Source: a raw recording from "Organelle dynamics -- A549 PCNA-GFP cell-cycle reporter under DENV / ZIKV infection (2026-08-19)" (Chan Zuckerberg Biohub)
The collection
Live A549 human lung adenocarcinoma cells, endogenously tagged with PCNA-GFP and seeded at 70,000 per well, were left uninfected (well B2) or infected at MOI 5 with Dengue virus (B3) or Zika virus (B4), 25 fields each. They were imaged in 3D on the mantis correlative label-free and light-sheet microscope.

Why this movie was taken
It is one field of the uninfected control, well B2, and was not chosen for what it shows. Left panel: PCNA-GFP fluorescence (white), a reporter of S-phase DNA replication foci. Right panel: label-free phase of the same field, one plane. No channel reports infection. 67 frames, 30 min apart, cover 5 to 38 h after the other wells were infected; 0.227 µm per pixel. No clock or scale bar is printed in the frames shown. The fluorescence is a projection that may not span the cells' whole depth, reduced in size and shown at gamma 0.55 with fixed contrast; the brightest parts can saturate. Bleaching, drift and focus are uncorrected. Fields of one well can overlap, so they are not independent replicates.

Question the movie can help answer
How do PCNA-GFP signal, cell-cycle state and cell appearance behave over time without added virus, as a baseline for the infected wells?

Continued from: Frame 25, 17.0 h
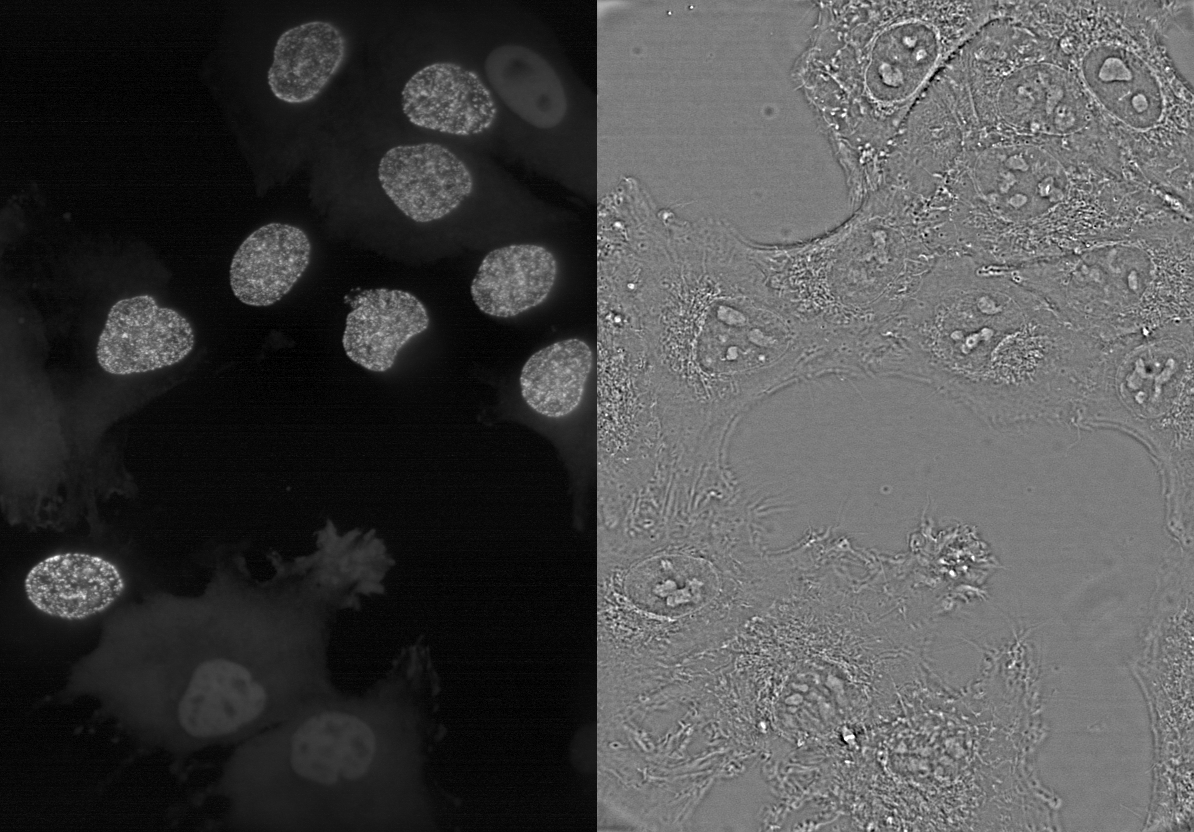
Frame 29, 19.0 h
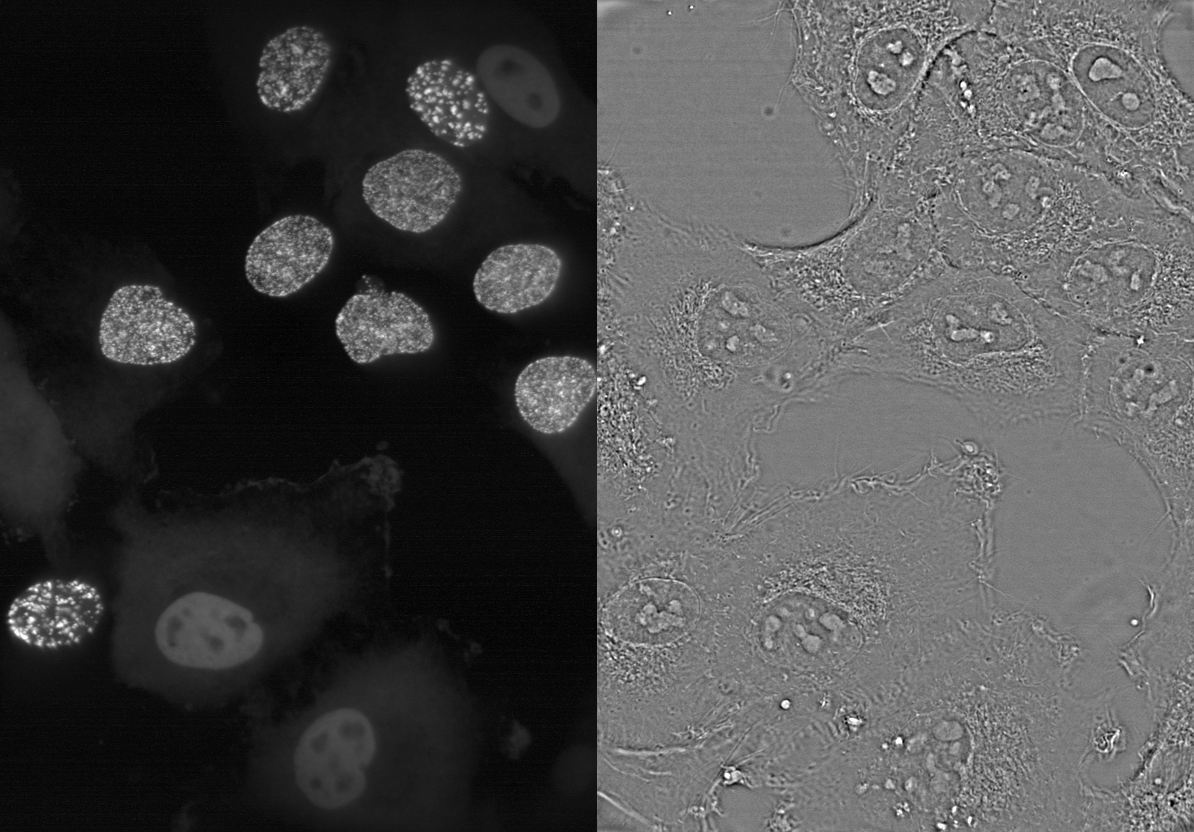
The late-S program is now reaching the island. The cell beside the dim top-right nucleus changes from dense foci at 17 h to brighter clusters by 18.5 h and well-separated ones at 19 h, and the uppermost replicator coarsens more mildly. Forks are probably shifting from many mid-S sites to fewer, larger heterochromatin domains. Most neighbours keep fine, dense foci, so their near-common start is spreading out. The elongated cell is further along, its clusters now bright on a nearly emptied background after at least 14 h in S.

Both daughters remain in G1, without foci about 2.5 h after their nuclei re-formed. Their nuclei enlarge and brighten against the cytoplasm around distinct nucleolar gaps, consistent with continuing PCNA import. The upper daughter's ruffles resolve into a broad lamella advancing toward the island.

The lobed nucleus changes shape but keeps a dim, punctate protrusion, possibly a chromatin-containing bleb, here without added virus. The top-right nucleus stays diffuse.

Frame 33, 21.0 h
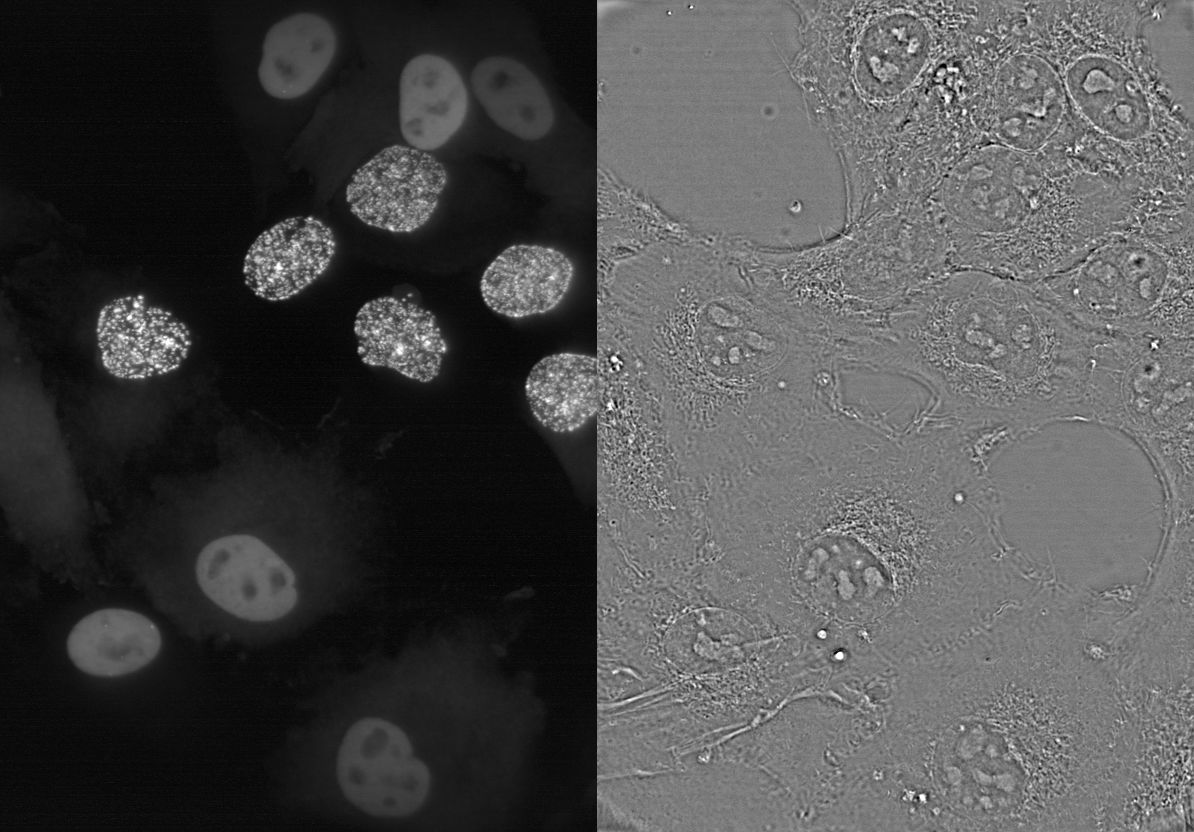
Three more cells finish S phase and enter G2 by the same fast final step. In the elongated cell, bright clusters at 19 h become sparse spots on a brighter nucleoplasm at 19.5 h. Only a few specks remain at 20 h, so its S phase lasted about 15 h or more. The cell beside the top-right nucleus follows in step, and the uppermost replicator is about 30 to 60 min behind. As late heterochromatin is finished, unloaded clamps probably refill the soluble pool.

The edge cell follows, with foci that coarsen and separate by 21 h, while the lobed nucleus and its neighbour gain bright patches. Foci persist in the lobed nucleus's protrusion, strengthening the case that it holds chromatin.

Both daughters remain in G1 about 4.5 h after their nuclei re-formed. The upper one's ruffling lamella meets the island, its ruffles subside and the gap shrinks to a small hole, probably reflecting contact inhibition. The top-right nucleus remains diffuse after 16 h, suggesting prolonged G1 or arrest. No visible cell divided or died.

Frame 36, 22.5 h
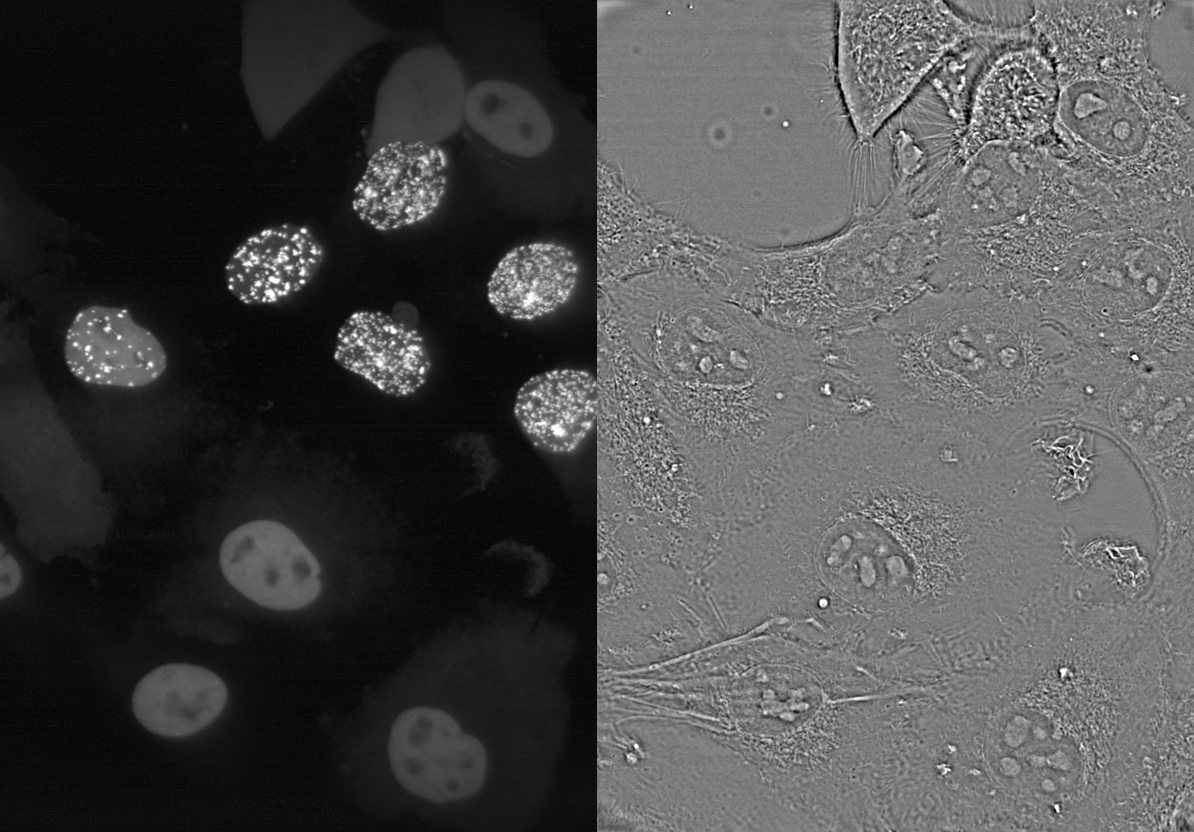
Two neighbouring island cells, the uppermost replicator and the one beside the top-right nucleus, enter mitosis in the same 30 min interval. Both hold nuclear PCNA at 22 h; by 22.5 h it spreads dimly through angular, thickened bodies trailing retraction fibers, as after nuclear envelope breakdown. Their G2 lasted roughly 1.5 to 2.5 h, shorter than the bottom cell's, while the elongated cell, which left S about when they did, remains in G2.

The edge cell nears the end of S: its dense clusters at 22 h become sparse spots on brighter nucleoplasm by 22.5 h, again fitting rapid clamp unloading. Its upper neighbour, the lobed nucleus and others coarsen behind it. The lobed nucleus's protrusion still has a focus at 21.5 h but is round and smooth from 22 h, while foci persist in the main nucleus. Replication there has probably finished first. This does not undo the earlier evidence for chromatin, since whole nuclei also turn smooth when S ends.

Both daughters remain in G1 after about 6 h. The small gap has closed, and ruffling lamellae invade the larger one. The top-right nucleus stays diffuse.

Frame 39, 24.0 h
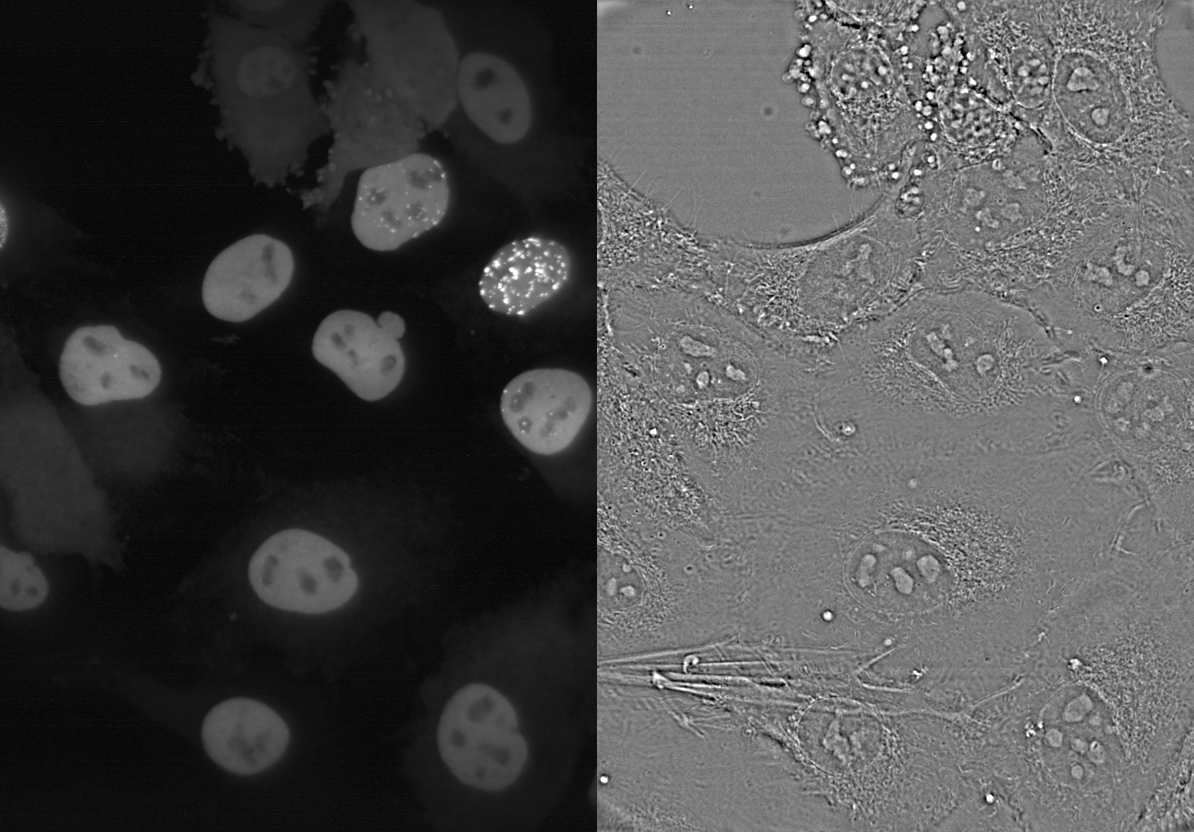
The island is finishing S phase in a wave. The edge cell loses its last spots by 23 h, its upper neighbour is almost clear by 23.5 h, and the lobed nucleus is smooth by 24 h. The nucleus below the dividing cells and the rightmost one drop from coarse clusters at 23.5 h to a few rim or perinucleolar specks at 24 h. In each, the nucleoplasm brightens, again fitting clamp unloading. Only one fully visible island nucleus remains clearly in late S. The lobed nucleus's S phase lasted about 15.5 to 16 h. Its protrusion brightens alongside it, so they probably share soluble PCNA, but this does not show chromatin inside.

The two mitotic island cells bleb heavily, and by 24 h the field's upper edge holds blebbing cells with faint re-formed nuclei and mostly cytoplasmic PCNA, indicating new daughters, though not all are in view.

The larger gap closes. No foci appear in the lower cells, where the daughters are about 7.5 h into G1; the top-right nucleus stays diffuse.

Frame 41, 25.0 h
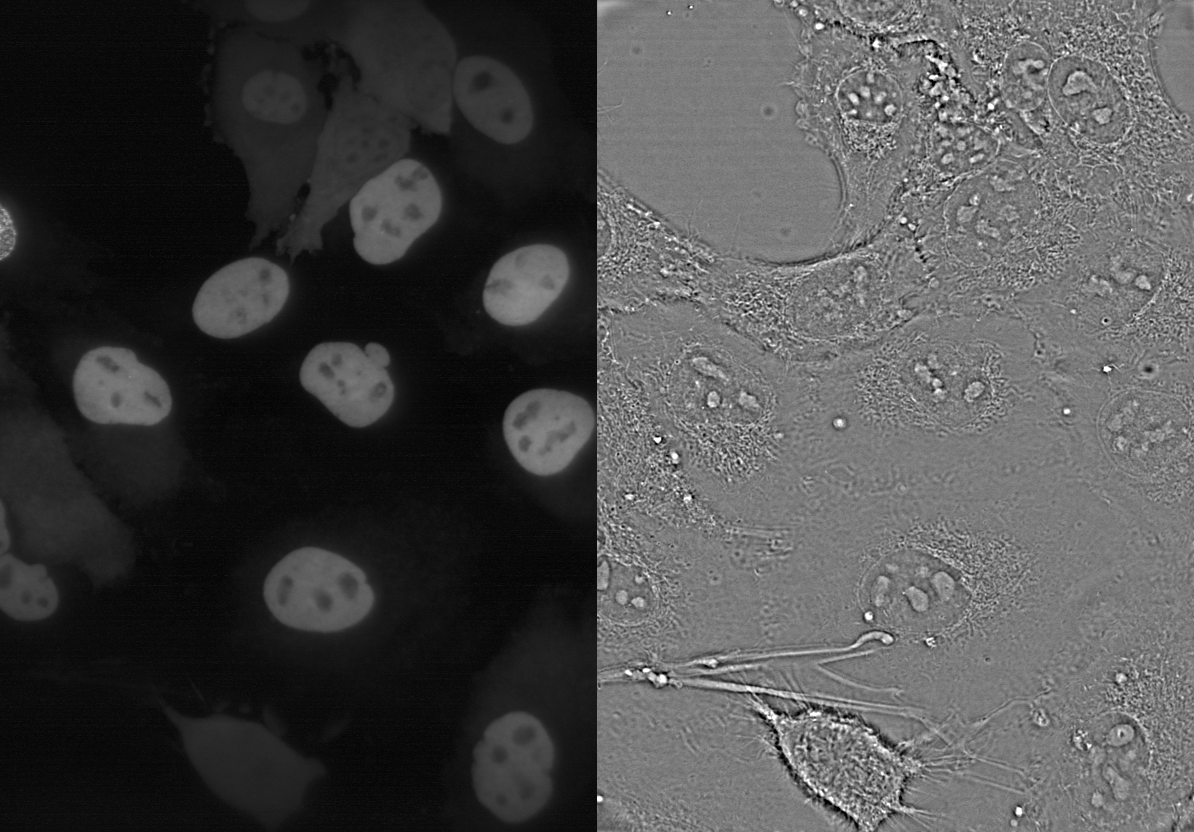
The island's replication wave ends, while the elongated cell, which has moved to the lower field, enters mitosis. The last fully visible late-S island nucleus loses all its bright, separated clusters within 30 min and is nearly smooth by 24.5 h, as are the two that had only specks. These cells now hold soluble PCNA in G2. A nucleus at the left edge still carries foci.

The elongated cell keeps a distinct PCNA-filled nucleus until 24.5 h. By 25 h PCNA spreads dimly through a thick, tapering body with retraction fibers, again fitting nuclear envelope breakdown and adhesion loss. Its G2 lasted about 4.5 to 5 h, roughly twice that of the two island cells, so G2 length varies without virus.

The new upper daughters stop most of their blebbing and spread along the gap. One has distinct nucleoli in phase, and its nuclear PCNA is rising slowly, consistent with import. The two remaining lower nuclei, the older daughters, stay without foci about 8.5 h into G1; the top-right nucleus stays diffuse.

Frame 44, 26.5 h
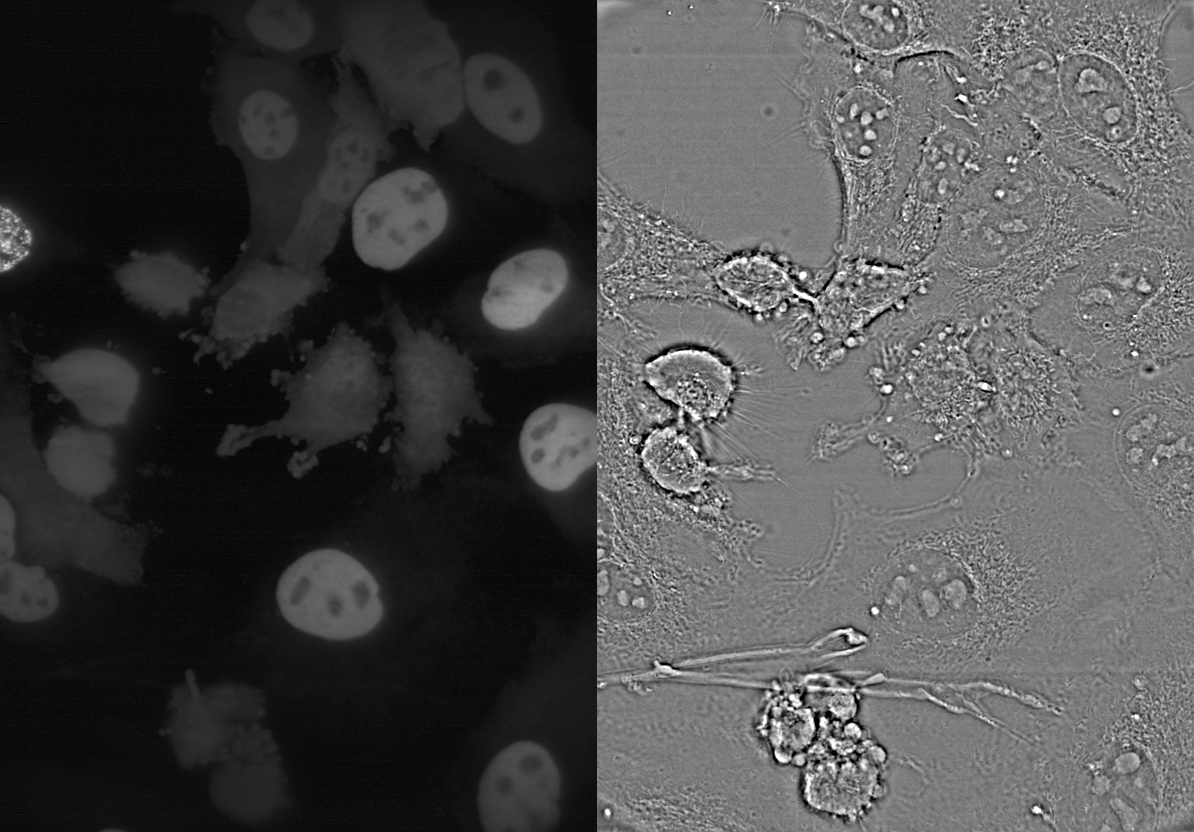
The G2 cohort now divides in a burst: three island cells enter mitosis and split within about 1 to 1.5 h, each roughly 1.5 to 3 h after its S phase ended. The lobed nucleus leads. At 25.5 h its PCNA is mottled and its nucleoli have faded, probably because condensing chromosomes exclude the soluble clamp. At 26 h two dark bands cross the PCNA-filled cell, consistent with anaphase chromosome masses, and by 26.5 h two blebbing daughters are spreading. Its lobed shape and protrusion did not prevent a two-way division. Its upper neighbour is round at 26 h and two cells by 26.5 h, while the edge cell is in cytokinesis.

The lower cell is slower. A faint dark bar, consistent with an aligned chromosome plate, crosses the round cell at both 25.5 and 26 h, before it becomes a blebbing cluster with perhaps three lobes. Any delay therefore seems to follow alignment, perhaps while a few attachments are still being corrected, and its daughter number is unclear.

The earlier upper daughters' nuclei grow more distinct, consistent with continuing PCNA import. The left-edge nucleus carries coarse late-S clusters. The older daughters, about 10 h into G1, and the top-right nucleus still show no foci.

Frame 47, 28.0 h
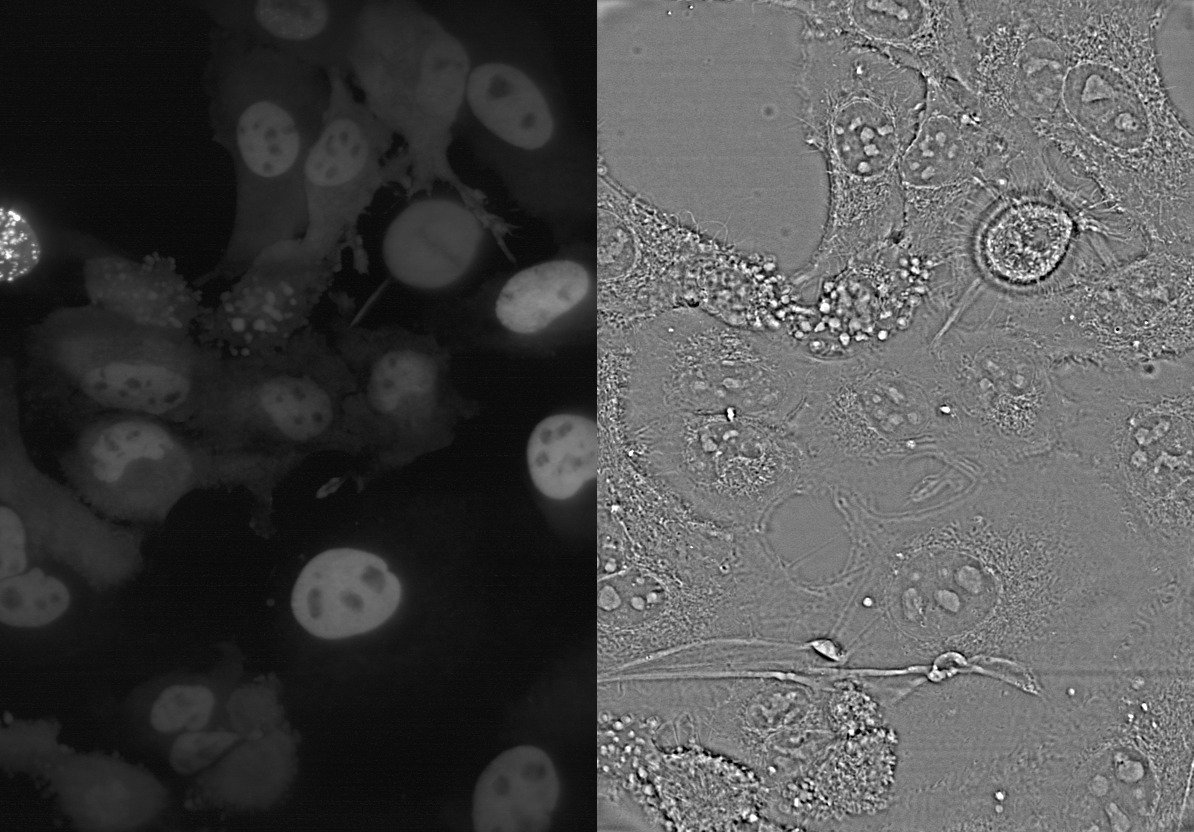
A delayed member of the island's G2 cohort now enters mitosis. At 27.5 h its nucleolar gaps blur and its PCNA turns mottled, as expected if condensing chromosomes exclude the soluble clamp. By 28 h it is round, with retraction fibers and a faint dark bar across PCNA-filled cytoplasm, consistent with a metaphase plate seen edge-on. Its G2 lasted about 3 to 3.5 h. A bright right-hand neighbour is mottled with faded nucleolar gaps by 28 h, so it is probably in prophase. A cell at the lower-left edge also rounds, then appears as blebbing, spreading cells by 28 h.

The recent island daughters restart G1 at different speeds. Two pairs flatten, show faint nuclei by 27 h and have distinct nucleolar gaps by 28 h, fitting envelope re-formation and PCNA import. The uppermost pair still blebs heavily about 1.5 h after splitting, so prolonged blebbing also occurs without virus.

The slow lower cell leaves two closely placed nuclei beside a blebbing body that may hold a third, strengthening suspicion of an abnormal division. The left-edge replicator keeps bright late-S clusters; the older daughters and top-right nucleus remain without foci.

